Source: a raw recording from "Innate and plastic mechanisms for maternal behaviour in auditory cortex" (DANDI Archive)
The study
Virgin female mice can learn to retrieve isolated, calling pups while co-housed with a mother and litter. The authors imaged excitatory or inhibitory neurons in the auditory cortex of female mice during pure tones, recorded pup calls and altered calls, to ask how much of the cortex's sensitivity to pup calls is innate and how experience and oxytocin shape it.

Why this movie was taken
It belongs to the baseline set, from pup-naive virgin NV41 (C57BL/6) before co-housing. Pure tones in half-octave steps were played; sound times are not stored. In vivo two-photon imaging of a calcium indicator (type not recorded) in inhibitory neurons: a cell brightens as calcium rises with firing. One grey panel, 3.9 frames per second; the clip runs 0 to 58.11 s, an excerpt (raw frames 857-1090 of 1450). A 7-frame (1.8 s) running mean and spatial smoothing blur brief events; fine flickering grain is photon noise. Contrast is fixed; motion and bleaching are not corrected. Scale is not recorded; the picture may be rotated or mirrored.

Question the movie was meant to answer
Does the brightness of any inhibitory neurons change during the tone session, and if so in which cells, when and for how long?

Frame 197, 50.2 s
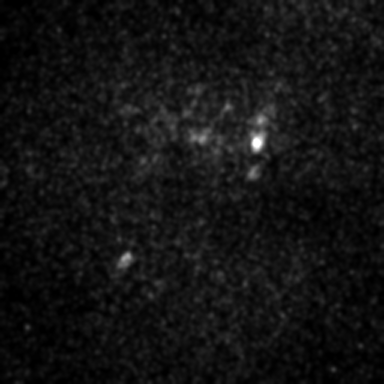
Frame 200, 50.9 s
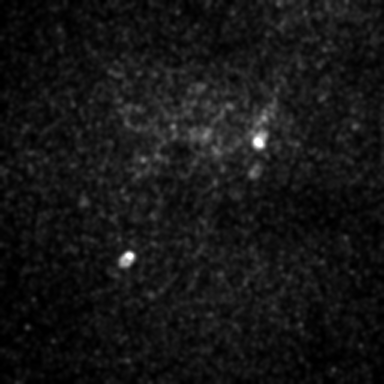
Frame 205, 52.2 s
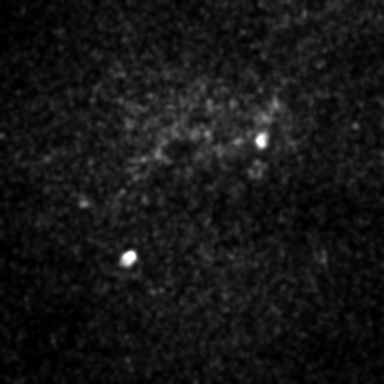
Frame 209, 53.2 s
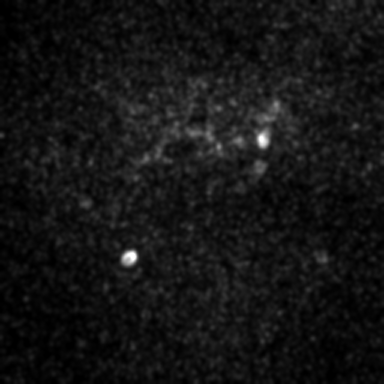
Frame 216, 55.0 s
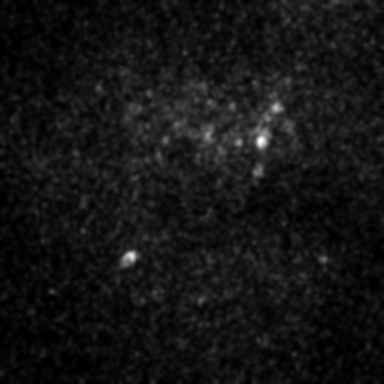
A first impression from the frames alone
One interneuron brightens at least threefold, in two phases, and starts as the tissue starts to slide. Seen: after 50 s within a narrow range, the distant soma climbs from about 49.9 s, reaches display white, dips near 55.5 s, peaks again near 57 s and falls. The other bright soma does not share the first climb. The climb and the whole-field slide begin within a few frames of each other. Inference: movement or arousal may have driven the cell, with two bouts of spiking, or the slide brought a brighter slice of soma into focus. Known: arousal changes the activity of some auditory cortical interneurons. Nothing here links the rise to a tone.

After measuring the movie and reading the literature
Cell brightens as the tissue slides sideways
One inhibitory neuron in a mouse's hearing cortex looks about four times brighter after 50 seconds, but the tissue slides at the same moment and the scene around it changes, so a shift of focus and real nerve activity cannot be told apart in this movie.

What cannot be tested comes first. There is no z-stack or static channel, no running or pupil record and no tone times, so the cause of this brightening is untested. Counts of the spots around the cell came out partly against my first reading, and I have lowered it.

What is seen is one event in one cell. The isolated soma sits near 172 units, climbs from frame 197 (49.9 s) to 711 at frame 204, dips to 377 at frame 218, rises to 606 at frame 223 and ends at 382. The first peak is a lower bound because of clipping. The other bright soma dims over the first phase. The tissue slides by up to 6.9 pixels, starting in the same frame within the 1.8 s blur.

The scene also changes. After alignment, the pattern of faint structures falls from a correlation of 0.80-0.83 with the earlier scene to 0.60, and stays near 0.65. Further lateral shift does not restore it. Averaging over a moving field does not explain it either: simulated blur gives 0.77-0.81 and lowers, rather than raises, the soma's peak. The fixed contrast could not create the rise, but the excerpt ends before the tissue returns, so recovery cannot be followed. One spot that brightened about 4.5-fold in a still field left the correlation unchanged.

My best guess is that movement changed the imaged plane and caused most of the rise, about 45%. A mixture with real calcium is about 30%, and mainly movement- or arousal-driven firing about 22%. Against a pure plane change, 13 of 16 established spots do not change significantly and only 1 dims, while gains are commoner. The soma differs at similar lateral shift, its second peak is missing from the mean of gained pixels, and the growth of its outline in the second peak is within the baseline range.

Across six movies, 5 of 5 slides contain spots that rise threefold or more, against 3 of 90 still windows; two of those slides are very short. In one same-mouse movie spots appear while others vanish, and the scene then returns. This pairing of slides with brightening is what both focus and movement-driven firing predict, so it does not choose between them.

The record says the videos are not aligned; the source paper could not be opened. The nearest opened paper, PMC7318612, already shows depth shifts during running that brighten some structures and dim others, with the caution that larger structures should change less. Nothing is established here beyond another motion-confounded segment, to be excluded or corrected before responses are measured.

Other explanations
1. Mixed: plane change plus a real calcium rise, perhaps mostly the second phase (about 30%). For: the second peak is not in the gained-pixel mean; A is low at frame 228 while the scene is still displaced. Against: 2 of the other 34 first-peak spots (B and the one at (205,79)) share the rise-dip-rise or dip-rise, against 3 of 256 in the still section, so a shared cause is possible; the sample is tiny.
2. Mainly movement- or arousal-driven firing (about 22%). For: gains outnumber losses (16 to 1 in the selected set, 2 to 1 in the unselected), and diffuse signal in the upper cluster rises from 150 to 197; movement and arousal alter auditory cortical cells heterogeneously (PMC10216262, PMC6751373). Against: at least one established spot vanishes and pattern correlation stays low to the end. Behaviour is not recorded.
3. Tone response (about 2%): sound times not stored, untestable.
4. Display, bleaching, splice or noise (about 1%): fixed contrast, rise of about 29 baseline SD (539/18), gradual slide.

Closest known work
Nearest: PMC7318612 (opened). Running shifts imaging depth, commonly up to 5 um and never above 8 um; in one example a synaptic ROI dims while another brightens. Same: paired brightening and dimming with movement. Differs: synapses in visual cortex, with a measured z reference and running speed. It also notes that larger structures change relatively little over a few microns, which speaks against a purely focal fourfold change in a soma. Left as new: nothing established, only another instance of a motion confound.
PMC12121936 (opened): z-plane movement gives false-positive calcium signals, worst in subcellular structures.
PMC10216262 (opened): heterogeneous arousal and running modulation of SOM and non-SOM cells in auditory cortex; behaviour was measured there.
PMC6751373 (opened): heterogeneous movement effects on auditory cortex firing, by electrophysiology.
PMC8387235 (opened): related work with auditory cortex photometry.

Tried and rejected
A check used a wrong seed for the soma (label offset) and is discarded. Undoing the 7-frame average to compare with indicator kinetics was too noisy. First-change map against second phase: r = -0.02, inside the null. Gained- and lost-pixel means against A over frames 212-228: r = -0.01 and -0.53, both inside the null -0.70 to 0.71. Four chosen gained markers follow A (r = 0.89), but one of the four does not share the second phase (Z = -3.5) and they were chosen from the same frames; not relied on. Area growth of A: downgraded because baseline reaches 133 px. A check failed and was rerun as a check. Source paper not reachable.

